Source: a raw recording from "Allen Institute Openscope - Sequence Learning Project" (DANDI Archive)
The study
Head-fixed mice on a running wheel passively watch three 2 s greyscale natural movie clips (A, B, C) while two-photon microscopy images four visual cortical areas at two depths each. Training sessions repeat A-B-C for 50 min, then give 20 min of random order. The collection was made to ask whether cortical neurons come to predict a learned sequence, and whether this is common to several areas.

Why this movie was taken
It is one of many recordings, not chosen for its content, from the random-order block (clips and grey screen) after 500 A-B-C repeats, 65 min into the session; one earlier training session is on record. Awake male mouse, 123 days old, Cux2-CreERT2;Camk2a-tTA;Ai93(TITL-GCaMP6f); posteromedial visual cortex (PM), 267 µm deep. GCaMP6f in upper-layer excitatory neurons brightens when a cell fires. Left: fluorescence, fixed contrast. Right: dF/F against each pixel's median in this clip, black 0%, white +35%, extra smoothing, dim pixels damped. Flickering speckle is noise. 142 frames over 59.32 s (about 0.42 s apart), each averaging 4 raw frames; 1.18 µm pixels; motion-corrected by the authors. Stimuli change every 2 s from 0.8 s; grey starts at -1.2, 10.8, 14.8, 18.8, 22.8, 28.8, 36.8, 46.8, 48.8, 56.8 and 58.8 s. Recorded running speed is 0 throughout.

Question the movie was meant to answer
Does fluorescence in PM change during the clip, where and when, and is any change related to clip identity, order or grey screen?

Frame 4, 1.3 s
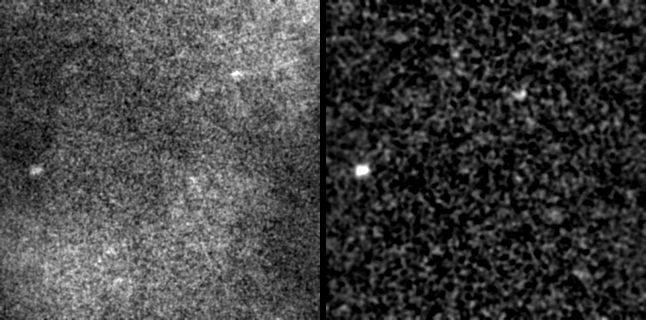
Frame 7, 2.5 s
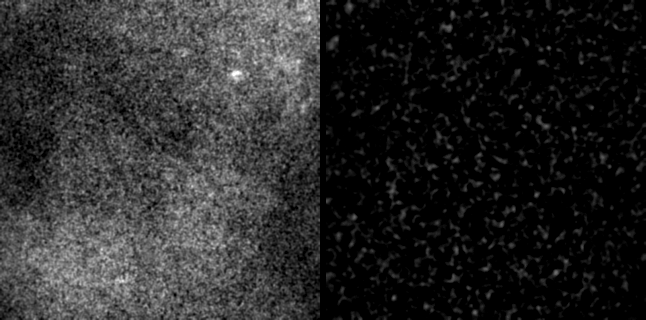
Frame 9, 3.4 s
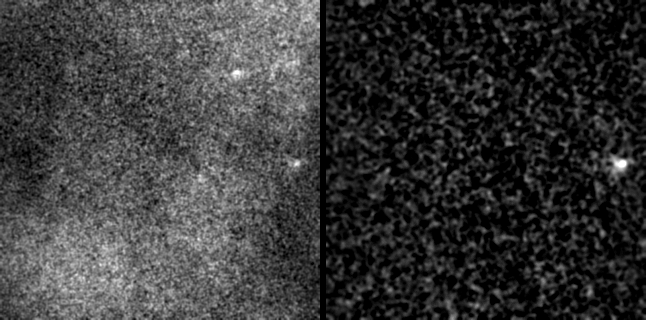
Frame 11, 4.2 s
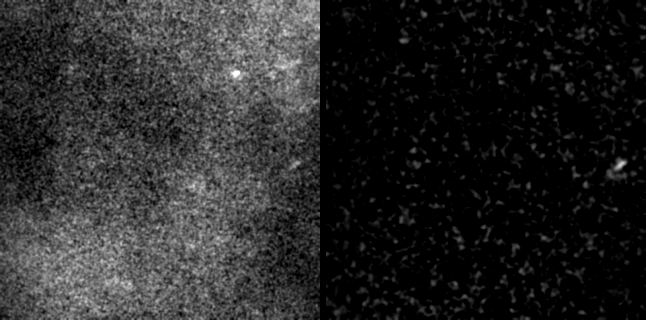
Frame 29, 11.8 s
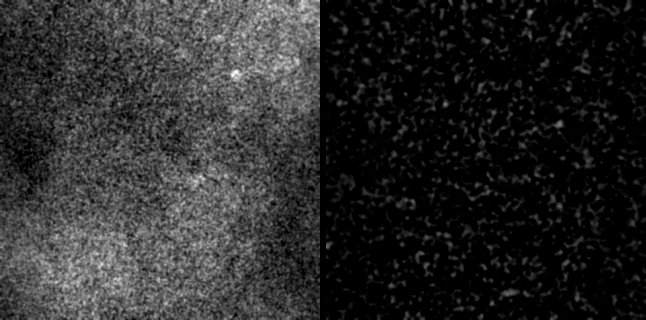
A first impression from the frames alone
Clip B responses of one neuron follow what came before: 3 of 3 after grey or A, 0 of 4 after C or B. The summary calls this cell an unreliable B responder. Sorting the seven B clips by predecessor gives a sharper pattern. It fired in B at 0.8 s (after grey), 12.8 s (after grey) and 52.8 s (after A, the only trained A-to-B transition here). It stayed silent in B at 6.8 and 42.8 s (after C) and at 44.8 and 54.8 s (after B). A neuron whose response to a clip depends on its predecessor is what sequence learning could produce. Adaptation by image content in C or B would do the same without learning. The pattern was found after looking, with seven trials and about 20 cells, so chance is quite possible.

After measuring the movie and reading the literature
Context-dependent firing of one visual neuron likely chance
One neuron in a mouse's visual cortex responded to three of seven showings of the same film clip, and although those three happened to follow a blank screen or clip A, so few trials with a pattern chosen afterwards cannot be told apart from ordinary unreliable firing.

The decisive test cannot be run here: this neuron over every B clip of the 20 min block, sorted by predecessor, and before training. In this excerpt there are 7 B trials and 1 A-to-B trial in 1 cell.

The observation holds. At the soma named, fluorescence rises about a second after onset in 3 of 7 B clips (0.8, 12.8, 52.8 s; peak z 5.8, 7.7, 5.7) and stays at baseline in 4. Silent trials have mean z from -0.9 to 0.6 against 3.4 to 7.1. The split survives thresholds from 1.5 to 3 but the A-to-B trial is lost at 4. Focus, motion and neuropil do not explain it.

One correction matters. The weak event at 52.2 s lies in clip A. The cell therefore also answers A, in 1 of 4 trials, and the only A-to-B trial opens in the tail of that event, with a second rise at the usual B latency.

Gating by context is not supported. Of 35 possible outcomes, 3 (8.6%) look fully predecessor-determined before any choice of cell, and across the field 1 such case was found where 0.26 were expected, P 0.25. In four movies, 9 of 14 cells with two or more B responses gave both outcomes after the same predecessor. The other 23 cells here show no advantage for B after grey or A, P 0.64.

The same field was recorded four days earlier (alignment 0.76; 0.92 around the cell). All 10 B clips there followed A, yet the mean response was 3.7 +/- 11.3 raw units against 192 or more here. One trial may hold a weak response. A-to-B order alone was thus not enough then. Learning afterwards is not excluded, and identity of the cell is inferred from position. In the other three movies the pattern appears in 0 of 12 cells.

Against my reading: the split is complete; responding is slightly higher after grey in 4 of 4 movies, none significant; A clips in this field drew responses only after grey; and one movie has an uncorrected excess of predecessor-determined cells, P 0.03. These favour adaptation, which I put at 20%. Unreliable movie responding with chance order stays first at 70%, slow state 5%, learned facilitation 3%, artefact under 2%. All are judgements; cause is untested.

The nearest paper opened describes V1 cells answering repeated clips in timed but stochastic episodes (PMC8397750). Dependence on the preceding stimulus is known for gratings (PMC9981605). Nothing new is established. No source paper was found.

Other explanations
1) Adaptation without learning by preceding C or B, or recovery after grey: about 20%. For: 2 of 2 grey>B respond, 0 of 2 B>B and 0 of 2 C>B, the one A response follows grey, and the small after-grey excess in 4 of 4 movies. Within this field A-clip responses occur only after grey (6 of 50 cell-trials against 0 of 50; a check, includes the target and a doubly counted bright cell). Against: the A>B trial responds; 1 of 2 grey>A fails; the whole-field tests are not significant. 2) Slow state (arousal, gaze): about 5% as sole cause. The A and B events at 50.8-54.8 s come in a row, as a bout would give. Other cells are no more active on the responding B trials (1, 1, 0 of 23) than on the silent ones (2, 1, 2, 0 of 23). Running is 0; pupil not available. 3) Learned A-to-B facilitation: about 3%. For: the 1 A>B trial responds. Against: n = 1, opening in the tail of an A event; 2 of 3 responses follow grey; at most 1 weak response in 10 A>B trials 4 days earlier; trained-predecessor effect over other cells is not positive in 3 of 4 movies, none significant. 4) Focus, motion, neuropil: under 2%.

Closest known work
Nearest: PMC8397750 (opened in part): V1 excitatory cells imaged during repeated natural movie clips respond in sparse, precisely timed but stochastic episodes, with gain changing across weeks. Same: time-locked, variable responses and change across days. Differs: V1, no predecessor analysis. PMC9981605 (opened in part): V1 GCaMP6f; responses depend on the preceding grating (adaptation) and on expectation. Same: dependence on what came before. Differs: gratings, V1, many trials. PMC10849505 (opened in part): multi-day ABCD training in layer 2/3 V1 with a pre-training baseline; no error response to substitution, but activity at omitted elements. Differs: 250 ms gratings, V1. PMC12803279 (opened in part): global/local oddball in V1, separating adaptation from learned context. Left as new: nothing established; a single PM cell and seven natural clips only.

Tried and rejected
Focus loss or motion on silent trials. Missed responses (77% detection at 75% of the weakest; silent means within about 1.8 sem of zero). Threshold choice (stable 1.5-3, fails at 4). Refractoriness since the last B: B at 42.8 s fails after about 34 s without B, B at 12.8 s responds 4 s after the last B ended. Field-wide effects of grey, of same-clip repetition and of the trained predecessor: 16 tests over four movies, none below P 0.15. Excess of predecessor-determined cells: main P 0.25, rec_16015042 P 1.0, rec_16015706 P 0.35, rec_16015396 P 0.03; the last does not survive four tests, and that movie gave 10 negative-going control peaks and cells sharing the same two trials. Weak mean B response 4 days earlier: P 0.16-0.42 over three ROI sizes. Data handling: averaging 4 raw frames, the clip median and fixed contrast cannot place events in some B clips and not others, since raw-scaled fluorescence with a local annulus shows them; the 59 s excerpt can, because it leaves 7 B trials and 1 A>B trial. My first report called the field-wide B rates flat while including the target, and said 'no response' for the earlier session; both are corrected here.

